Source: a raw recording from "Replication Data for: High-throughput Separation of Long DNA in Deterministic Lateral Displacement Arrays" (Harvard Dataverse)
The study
The authors pump purified, dye-stained DNA through PDMS micropillar arrays (deterministic lateral displacement) and ask how DNA length, concentration and flow speed affect its sideways position at the outlet. There are no cells or enzymes; transport is passive.

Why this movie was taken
It is one of a pressure series comparing phage T4 DNA (166 kbp) at 2.3 and 23 µg/mL. This is the 23 µg/mL sample in 0.26x TE, above the overlap concentration, with water as running buffer, plus Pluronic; 22 C. Low salt swells the DNA, so the two concentrations also differ in salt. Pitch about 18 µm, gaps 2.8 µm, row shift 1/50. Sample enters along one side beside DNA-free buffer; which image side is not stated. Flow is bottom to top (inferred); speed at 200 mbar is not listed. Grey is widefield fluorescence of YOYO-stained DNA; pillars are unstained. 10x, 1.6 µm/pixel; 220 consecutive frames, 101.7 ms apart (exposure 100 ms), from 48.84 to 71.12 s of a 120 s recording. Flow start is unknown. Moving DNA is motion-blurred and apparent pattern motion may be aliased. Single molecules are not the target. Light smoothing, fixed contrast, gamma 0.7.

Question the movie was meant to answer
How is the DNA distributed across the array width near the outlet at this pressure and concentration, and does that distribution change or stay constant over time?

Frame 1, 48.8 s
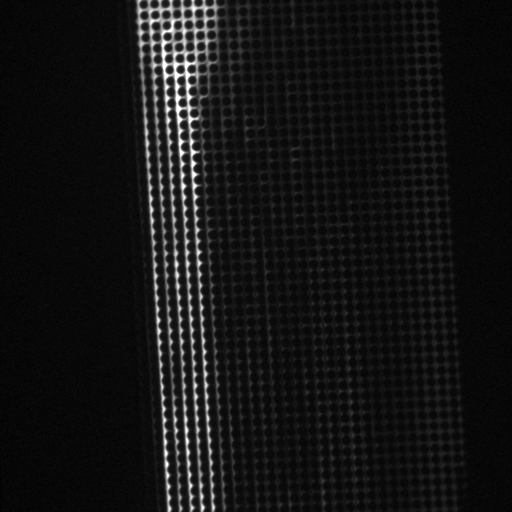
The system is a crowded solution of phage T4 DNA, 166 kbp coils stained with YOYO, pushed through a pillar array. Each row is shifted slightly, so particles small relative to the critical size follow the streamlines and zigzag back, while larger ones are bumped along the pillar columns. Standard estimates for this geometry put that size near 0.6 µm, below the expected size of a relaxed T4 coil, so bumping is likely. These coils also stretch and, above overlap, interact, so the solution may behave elastically rather than as independent particles. The recording asks where DNA sits near the outlet and whether that position holds.

DNA is already strongly confined to one side: about five adjacent lanes along one array edge carry most of it, and they follow the pillar columns, as displacement predicts. The rest of the array holds only faint DNA, with a few weak threads hooking around pillars. The band is not uniform along the flow. Upstream, DNA runs in narrow, separate lanes; toward the outlet it also fills the crosswise gaps and spreads over about seven or eight lanes, with a stepped edge. This is probably a DNA-rich patch where flow has become disturbed, but one frame cannot distinguish a travelling patch from a fixed widening or local clogging.

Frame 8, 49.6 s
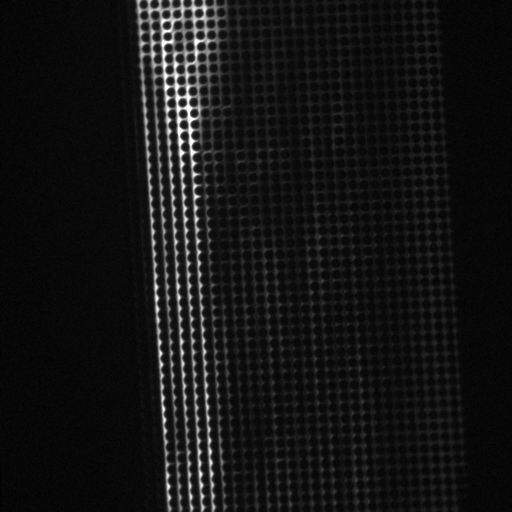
DNA slows sharply as it enters the wide, cross-linked zone near the outlet. Brightness patterns advance about three pillar rows per frame in the dense lanes upstream, but only about one row per frame inside the zone. DNA therefore piles up there and spreads into the crosswise gaps while still passing through, so the zone stays near the outlet instead of being carried out as one short patch. Upstream, the same five or so lanes stay sharp and bright, although the three on the edge side dim by about a fifth over this 0.8 s.

Within the zone DNA is being redistributed. The next two or three lanes first fade, then refill as a dimmer fringe reaching further upstream, while a less concentrated pocket appears inside the band. DNA is therefore crossing between lanes. Entangled, stretched coils may be making the flow elastically unstable; partial clogging or a change in the channel near the outlet could also slow and divert it.

In the sparse region, faint hooked threads change place from frame to frame, so this DNA is mobile rather than stuck to pillars.

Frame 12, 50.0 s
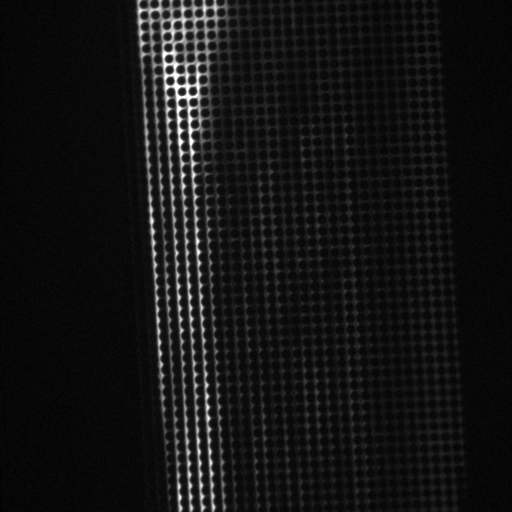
The stream feeding the disturbed zone is changing: the lane nearest the array edge is emptying from upstream. From about 49.8 s it loses more than half of its signal far upstream, and the dim stretch already extends several rows into view. Meanwhile the next lane in brightens, and the lane on the band's inner side brightens slightly. This weakens my earlier reading of a steady supply: the incoming stream is shifting inward by about a lane, probably because of a change generated further upstream. The broad sideways confinement still holds.

The disturbed zone itself does not shrink much. A bright reach of an inner dense lane slides outletward by a few pillar rows over 0.4 s, and the crosswise-filled core follows by a row or two at most, while the total DNA in its crosswise gaps is about unchanged. Behind the sliding reach, the lanes return to sharp, separate threads, so the gaps there are not permanently clogged. The next lane out fills dimly along the core's flank, which suggests DNA still leaks across lanes.

In the sparse region, the faint threads keep rearranging, without a clear trend.

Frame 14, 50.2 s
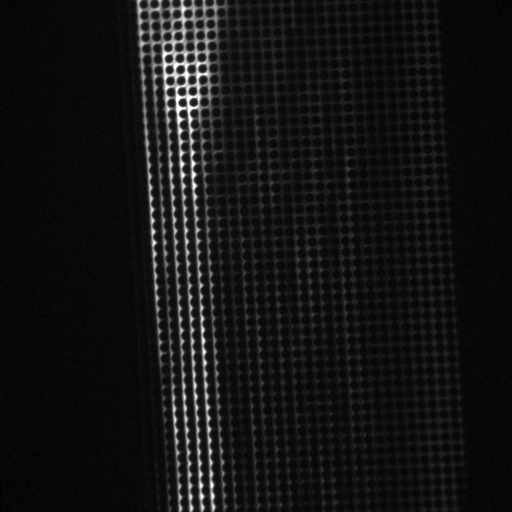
The disturbed zone now backs up slightly: DNA fills the crosswise gaps about one pillar row further upstream than at 50.0 s, and the core's inner flank fills more strongly by about a lane. The change is small, but it accumulates over both steps. A passive patch being carried out should not back up, so DNA is more likely flowing through a zone whose boundary shifts, perhaps set by elastic stress in stretched, overlapping coils. A changing local obstruction or aliasing between frames could also give this apparent motion.

The loss of DNA from the lane nearest the array edge is sweeping toward the outlet. Its dim stretch advances about seven rows in 0.2 s, roughly 600 µm/s and close to the speed of other patterns in the dense lanes. It is therefore a change in the incoming supply carried by the flow, and its leading edge is still far upstream of the core.

Overall confinement to the edge-side lanes persists; faint threads elsewhere rearrange without a clear trend.

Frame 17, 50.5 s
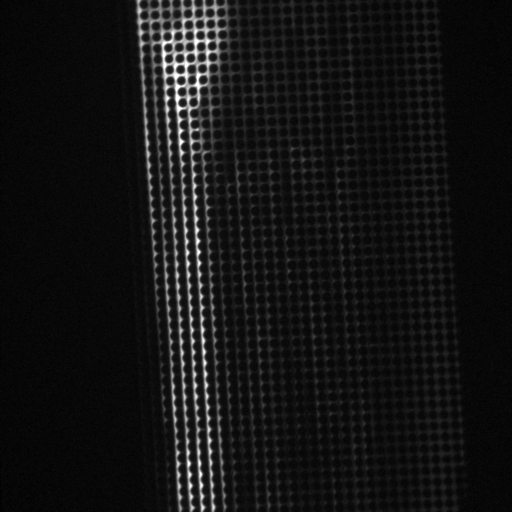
The disturbance is now reaching upstream along the inner flank of the DNA-rich band. In the inner bright lane just upstream of the core, a continuous thread gives way to dimmer DNA that hooks around successive pillars and spills into the next lane or two, developing step by step over several rows. Meanwhile the core's edge-side corner slips about one row toward the outlet, and the dense zone near the outlet widens by roughly half a lane to a lane. The boundary is therefore tilting, with its flanks moving in opposite directions, rather than shifting as a unit. That again fits poorly with a passive patch and better with a local instability of stretched, overlapping coils, although a changing obstruction remains possible.

Upstream, the dim stretch of the edge-side lane runs about another seven rows toward the outlet. It is still about ten rows short of the core, so this loss of supply cannot yet have tilted the front; the tilt has to come from within the zone or from other lanes. Most DNA remains confined to the same edge-side band.

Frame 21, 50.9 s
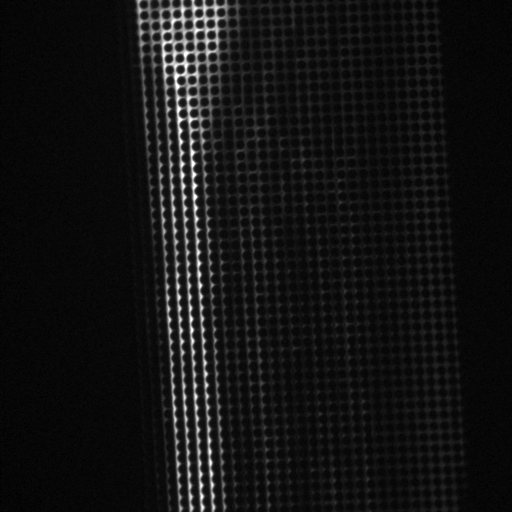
The disturbed zone is again giving way to ordered lanes along its upstream margin. Over 0.4 s, the strongly filled core withdraws a row or two toward the outlet, and the inner bright lane regains a continuous thread for a few rows where DNA was hooking around pillars. The upstream invasion in my last note was therefore short-lived. DNA still spreads sideways: a smooth, dimmer fringe flanks the core, and nearest the outlet the dense zone gains faint DNA in about one more lane. Elastic stress in the stretched, overlapping coils may be building and relaxing locally.

Dilute DNA beside the band slows too. Its patterns advance about five rows per frame upstream but only about two per frame over the last dozen rows, where threads hook around pillars. The slowing therefore reaches beyond the dense band, which suggests the flow itself changes near the outlet.

The dim stretch of the edge-side lane now sweeps down to within about six rows of the outlet, beside the core, so the zone is just beginning to lose that part of its supply. Confinement persists.

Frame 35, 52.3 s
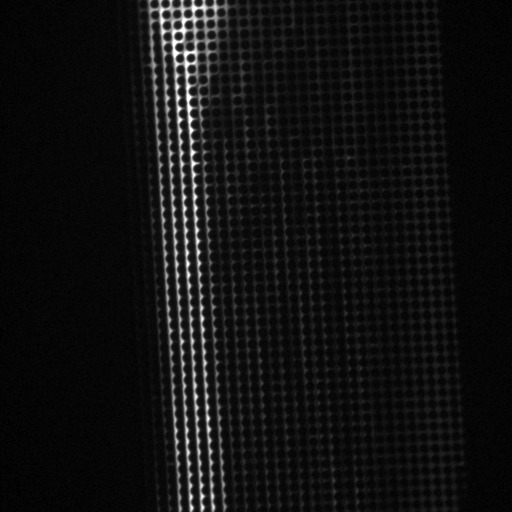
The disturbed zone retreats toward the outlet as its edge-side supply runs out. The emptied stretch of the edge lane reaches the outlet by about 51.2 s, roughly 1.4 s after it appeared far upstream, and that lane then carries little DNA, so the band narrows by about one lane. Over the same 1.4 s the crosswise-filled core pulls back fairly steadily. The loss is largest on the edge side, where DNA in the crosswise gaps falls by about a third, while the inner columns lose only about a tenth. Lower DNA loading probably contributes, although the core had begun to shrink slightly before the emptied stretch arrived.

Ordered displacement takes over the ground that is released. Behind the core the inner bright lane becomes a straight, continuous thread again, so those gaps were not permanently clogged.

In nearby dilute lanes, the hooked threads keep rearranging along a front near the outlet. DNA remains confined to the same side, but its outlet width has changed.

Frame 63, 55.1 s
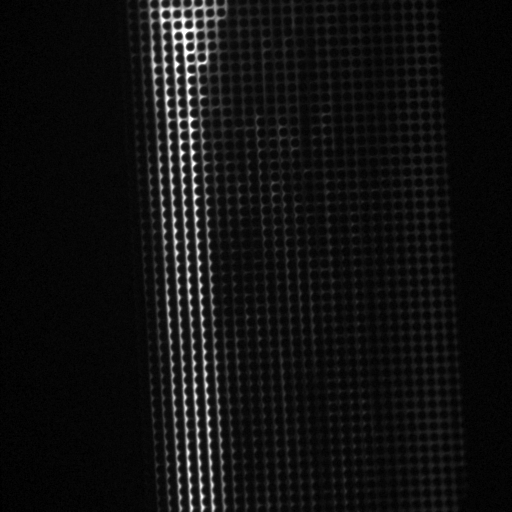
The disturbed zone has stopped retreating and now hovers: over 2.8 s its crosswise-filled core moves back and forth by a few pillar rows, ending close to where it began. The core's inner flank alternates between a diffuse fringe and a sharply stepped edge, so DNA is still exchanged between neighbouring lanes. A disturbance that persists here while the lanes feeding it stay orderly fits locally sustained elastic stress better than one passing patch, though a fixed obstruction near the outlet could also anchor it.

The inward shift of the supply holds. The emptied edge lane regains only faint DNA, about a quarter of its original signal, and the next lane in is nearly unchanged. A lane on the band's inner side brightens midway along the array, and the inner part of the core becomes denser. With the supply roughly steady, the core also holds its place.

Several rows upstream of the core, DNA now briefly bridges adjacent lanes, perhaps a new local disturbance. In the dilute lanes, hooked threads keep reappearing along a slanted, fluctuating front. Confinement to the same side persists.

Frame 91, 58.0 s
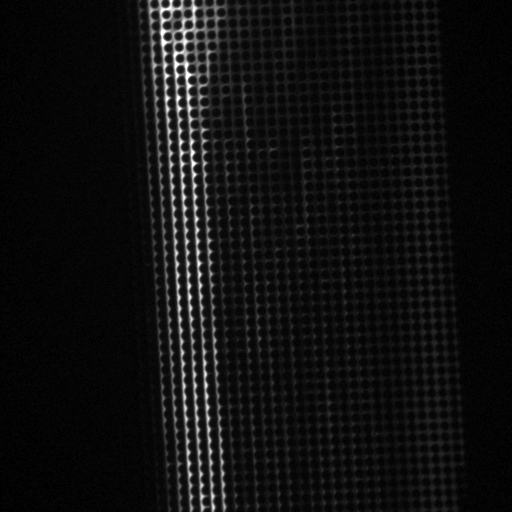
The disturbed zone still persists near the outlet and reaches slightly further upstream, mainly along its inner flank. The crosswise-filled core flickers by a row or two without trend until about 57.5 s. By 58.0 s, DNA forms a dimmer, smeared fringe beside the inner bright lane for several rows upstream of the stepped edge, so coils are again leaking between lanes there.

The incoming stream is making a second inward step. The next edge-side lane, now the band's margin, loses about a third of its signal upstream while an inner lane brightens by about a fifth. This loss enters the view near 56.8 s and travels toward the outlet, but by 58.0 s it is still more than ten rows short of it, so the outlet is still fed as before. The unchanged size of the core therefore does not yet test whether edge-lane loading matters.

The bridges seen upstream at 55.1 s disappear by 56.1 s, and small ones appear elsewhere later, favouring transient disturbance over clogging at those gaps. Hooked threads in the dilute lanes shift outletward, then return. Confinement remains broadly stable.

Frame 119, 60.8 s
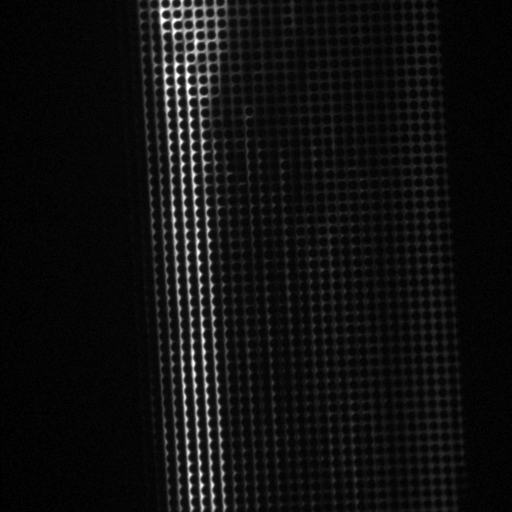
The disturbed zone contracts as the second loss of edge-side DNA reaches it. The thinned stretch arrives within about ten rows of the outlet near 58.5 s, and the crosswise-filled core loses about a fifth of its signal by 59.0 to 59.4 s, mostly on its edge side. It regains only part of this by 60.8 s. This is the second time that emptying of an edge lane and shrinkage of the core coincide, which strengthens the idea that DNA loading helps set the core's size.

The edge-side lanes now carry less DNA along much of their length, including at the outlet, while the core's inner side is fuller: DNA fills gaps around the inner pillars behind a sharp, stepped edge where at 58.0 s it formed a diffuse fringe. Elastic stress in overlapping coils could produce that switching, although a fixed obstruction could still anchor the site.

At 60.3 s a thin crosswise thread of DNA reaches from the band past several pillars, then is gone by 60.8 s, so that path is transient rather than stuck DNA. Same-side confinement persists, but its margins move inward by about a lane.

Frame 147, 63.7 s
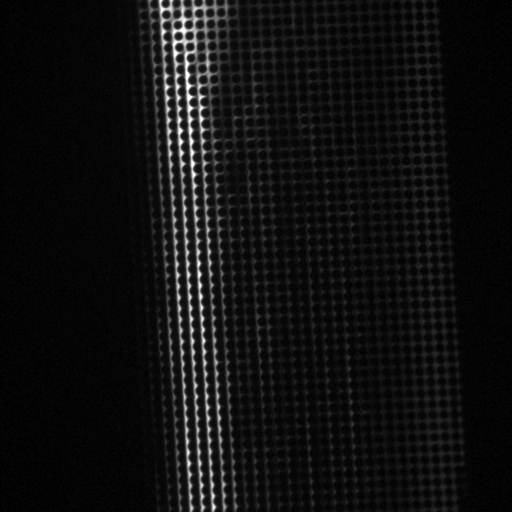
The disturbed zone goes through a small retreat and recovery. Its crosswise-filled core thins by about a tenth and stays low from about 61.2 to 62.9 s. It then rebuilds a stepped inner edge over several rows by 63.2 s, which smears into a diffuse fringe by 63.7 s. Elastic stress in overlapping coils may build and leak here, but the dips differ in size and duration and do not establish a rhythm. A fixed obstruction could still set the site.

Upstream, the supply keeps moving inward. DNA reaches about one more lane on the band's inner side, where the signal rises by about half, while the faint outermost lane loses more of what it had. At the outlet that faint lane also fades and the next lane stays weak, so the inward shift I described there at 60.8 s persists.

In the dilute lanes, hooked threads now cluster beside the band a few rows upstream of the core, so crossing between pillars is not limited to dense DNA. Same-side confinement persists.

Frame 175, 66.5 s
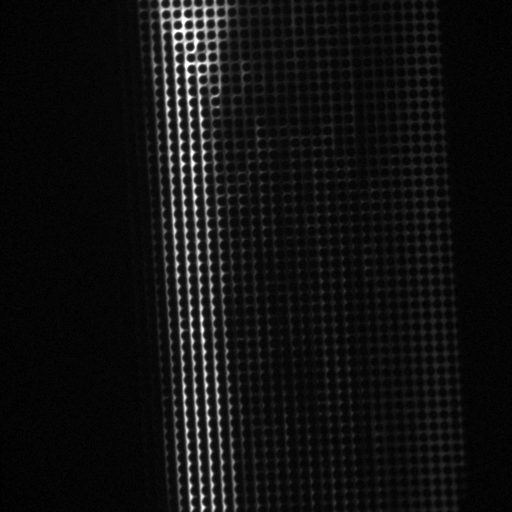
The disturbed zone stays anchored near the outlet, and its inner flank switches between two ways of handling DNA. It is stepped, with DNA hooked tightly around pillars, at 64.2 s. A dimmer, diffuse fringe spreads into the next lane or two by 65.1 s and persists at 65.6 s, then sharp hooks return at 66.0 s and creep about a row further upstream by 66.5 s. The core itself swells near 64.2 s, thins by about a fifth by 65.5 s and partly recovers, which looks like irregular switching. Elastic stress in overlapping coils may still build and leak sideways here.

At 66.0 s another thin thread of DNA runs crosswise from near the band past about five pillars, and it has mostly broken up by 66.5 s. Like the one at 60.3 s, this argues for transient cross-flow rather than stuck DNA.

Far upstream, the edge-side lanes hold roughly steady while an inner lane brightens further. At the outlet the inner lanes gain clearly, by about a third, so the dense core is weighted inward. Distribution within the band still drifts while same-side confinement holds.

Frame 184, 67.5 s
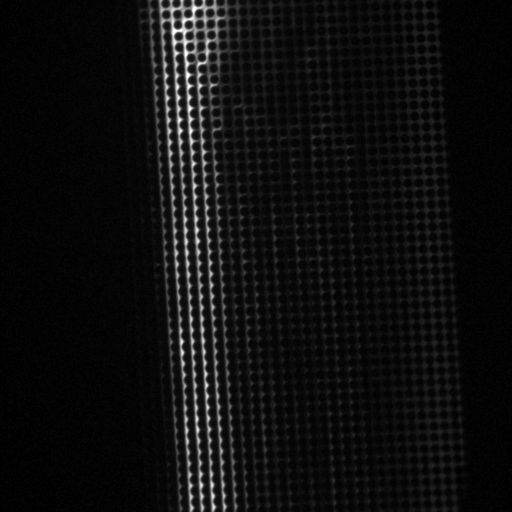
The disturbed zone stays anchored near the outlet and repeats its switch from leaking to stepped edge within one second. The inner flank first smears into a dim fringe over the next lanes, around 66.8 to 66.9 s. DNA then hooks around pillars again, and by 67.5 s a thin chain of hooks reaches about two rows further upstream than before. The core itself does not shrink: its apparent thinning matches a drop of about 14% in brightness across the whole image, DNA-free areas included, from 66.9 s. Only the flank changes, so the zone is not simply a rigid patch; locally building and relaxing elastic stress remains a plausible cause.

In the dilute lanes farther from the band, a front of hooked threads advances several rows outletward, quickly at first and then more slowly. That is the pattern expected if dilute DNA also slows as it nears the outlet. Upstream, the outermost edge-side lane fades by more than the general dimming and the faint inner margin gains a little, so the supply is still creeping inward. Same-side confinement is unchanged.

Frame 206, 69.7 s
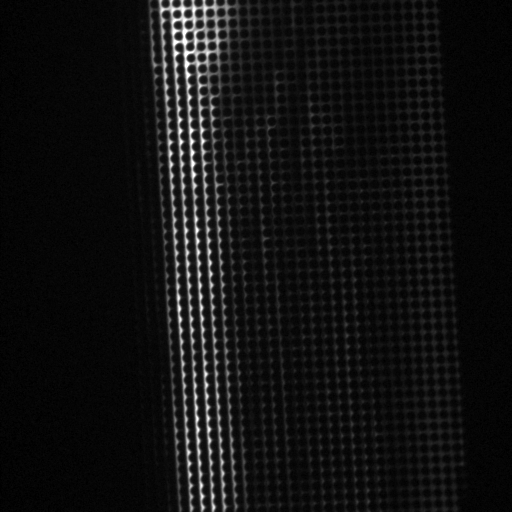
The disturbed zone holds its place near the outlet while its inner flank goes through another leak and partial rebuild. The thin chain of DNA hooks beside the inner lane is gone by 67.9 s. A diffuse fringe spreads into the next lanes at 68.2 to 68.6 s, steps return by 69.0 s, and by 69.7 s steps and fringe coexist. The two states are therefore not strictly alternating, which fits overlapping coils relaxing elastic stress at several pillars out of phase, though that cause remains inferred.

In the dilute region, DNA now gathers into longer threads a few lanes inward of the band. By 69.7 s one follows a pillar column over many rows and sidesteps around pillars nearer the outlet. Some dilute DNA thus also keeps to displacement lanes until the disturbed stretch, where it crosses between them.

At the outlet the outermost edge-side lane fades and the core is fuller inward, but same-side confinement persists.

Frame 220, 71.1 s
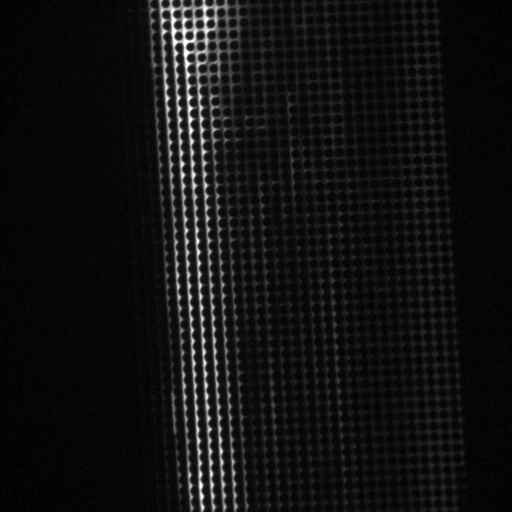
The disturbed zone ends the recording still anchored near the outlet, after one more contraction and rebuild of its inner flank. The flank loses about a fifth of its crosswise DNA by 70.2 s while the core barely changes, then DNA hooks around pillars along it at 70.6 to 70.9 s. By 71.1 s a dim fringe flanks the core, while thin bridges of DNA a few rows upstream cross several pillars into dilute lanes. Leak and hooks again coexist, which fits elastic stress in overlapping coils relaxing locally, though the movie cannot exclude a fixed feature setting the site.

Far upstream, the stream shifts inward: the edge-side lanes dim and the lanes beyond the band's inner side brighten. Short bright threads appear further outletward along that edge lane in successive views, probably DNA-rich stretches carried by the flow. Among the dilute lanes, a long thread follows one pillar column from 70.6 s and lasts to the end, so either DNA keeps feeding that lane or a strand is held there.

Over these 22 s, then, DNA stays confined to one side, but the band drifts inward, by about 1.4 lanes upstream and 1.1 at the outlet, without settling.

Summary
Crowded, YOYO-stained T4 DNA is pushed through a slightly row-shifted pillar array. Coils larger than the critical size should be bumped along pillar columns, while overlapping, stretched coils can also make the fluid elastic. At 48.8 s DNA is concentrated in about five lanes on one side. Upstream these run as separate threads, moving about three pillar rows per frame (roughly 550 µm/s). Over the last 20 or so rows the DNA slows to about one row per frame, fills the crosswise gaps and spreads inward over more lanes. The incoming band shifts inward in two steps plus a slow drift. The edge lane empties from 49.8 s, reaching the outlet by 51.2 s, and the next lane thins from 56.8 s, reaching it near 58.6 s. The disturbed core shrinks around each arrival (50.3–52.5 s, 58.6–59.4 s), so DNA loading probably helps set its size. Otherwise it hovers near the outlet, with irregular changes and a flank that alternates or mixes hooked DNA with a diffuse fringe. Elastic effects probably drive the flickering; the fixed location points to something about the outlet end of the device.

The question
Largely answered for this excerpt. Most DNA occupies one side of the outlet throughout, with only faint DNA elsewhere. The distribution is not constant: the band's centre moves inward by about 1.1 lanes at the outlet and 1.4 lanes upstream, mainly because the edge-side lane empties and never recovers, while inner lanes fill. There is no steady state in these 22 s. The entry side is unstated, so displacement is not proven, but the columns lean about 1.3° toward the DNA-rich side relative to the normal of the pillar rows, as displacement would require. In the companion recordings the band lies on the same side at 100 mbar but near mid-array at 1000 mbar, so its position depends on pressure. Bright lanes may saturate, and lamp steps (58.6, 66.9, 69.7 s) change brightness everywhere.

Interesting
1. DNA slows and leaves its lanes at the same distance from the outlet at 100, 200 and 1000 mbar, even though the 1000 mbar band is many lanes away. That argues against a clog at one or a few pillars and for a change in flow near the array's end; moderately sure. The core is steadiest at 100 mbar and fluctuates most at 1000 mbar, as an elastic instability would; lower confidence, because supply varies too. In square arrays of overlapping λ DNA, DNA-poor zones between successive pillars fill and shed in cycles (PMC10893274). Bead tracking with short exposures, and dilute DNA at matched speed and salt, would separate geometry from elasticity.

2. Dilute DNA also slows, from about five rows per frame to one or two, and forms hooked threads along a shifting front, with brief crosswise threads (60.3, 66.0, 71.1 s). The flow may turn sideways or spread out there, or tangled strands may catch on pillars; low to moderate confidence. Faster imaging of sparsely labelled T4 DNA beside flow tracers would distinguish these.

3. Faint signal evenly fills gaps near the far edge, scarcely changing while the dense band shifts, and it is there at 100 and 1000 mbar too. It could be small fragments or free dye left undisplaced on the entry side, adsorbed DNA or background light; low confidence. A DNA-free run, a buffer flush, local bleaching with recovery, and gel analysis of DNA collected there would separate these.

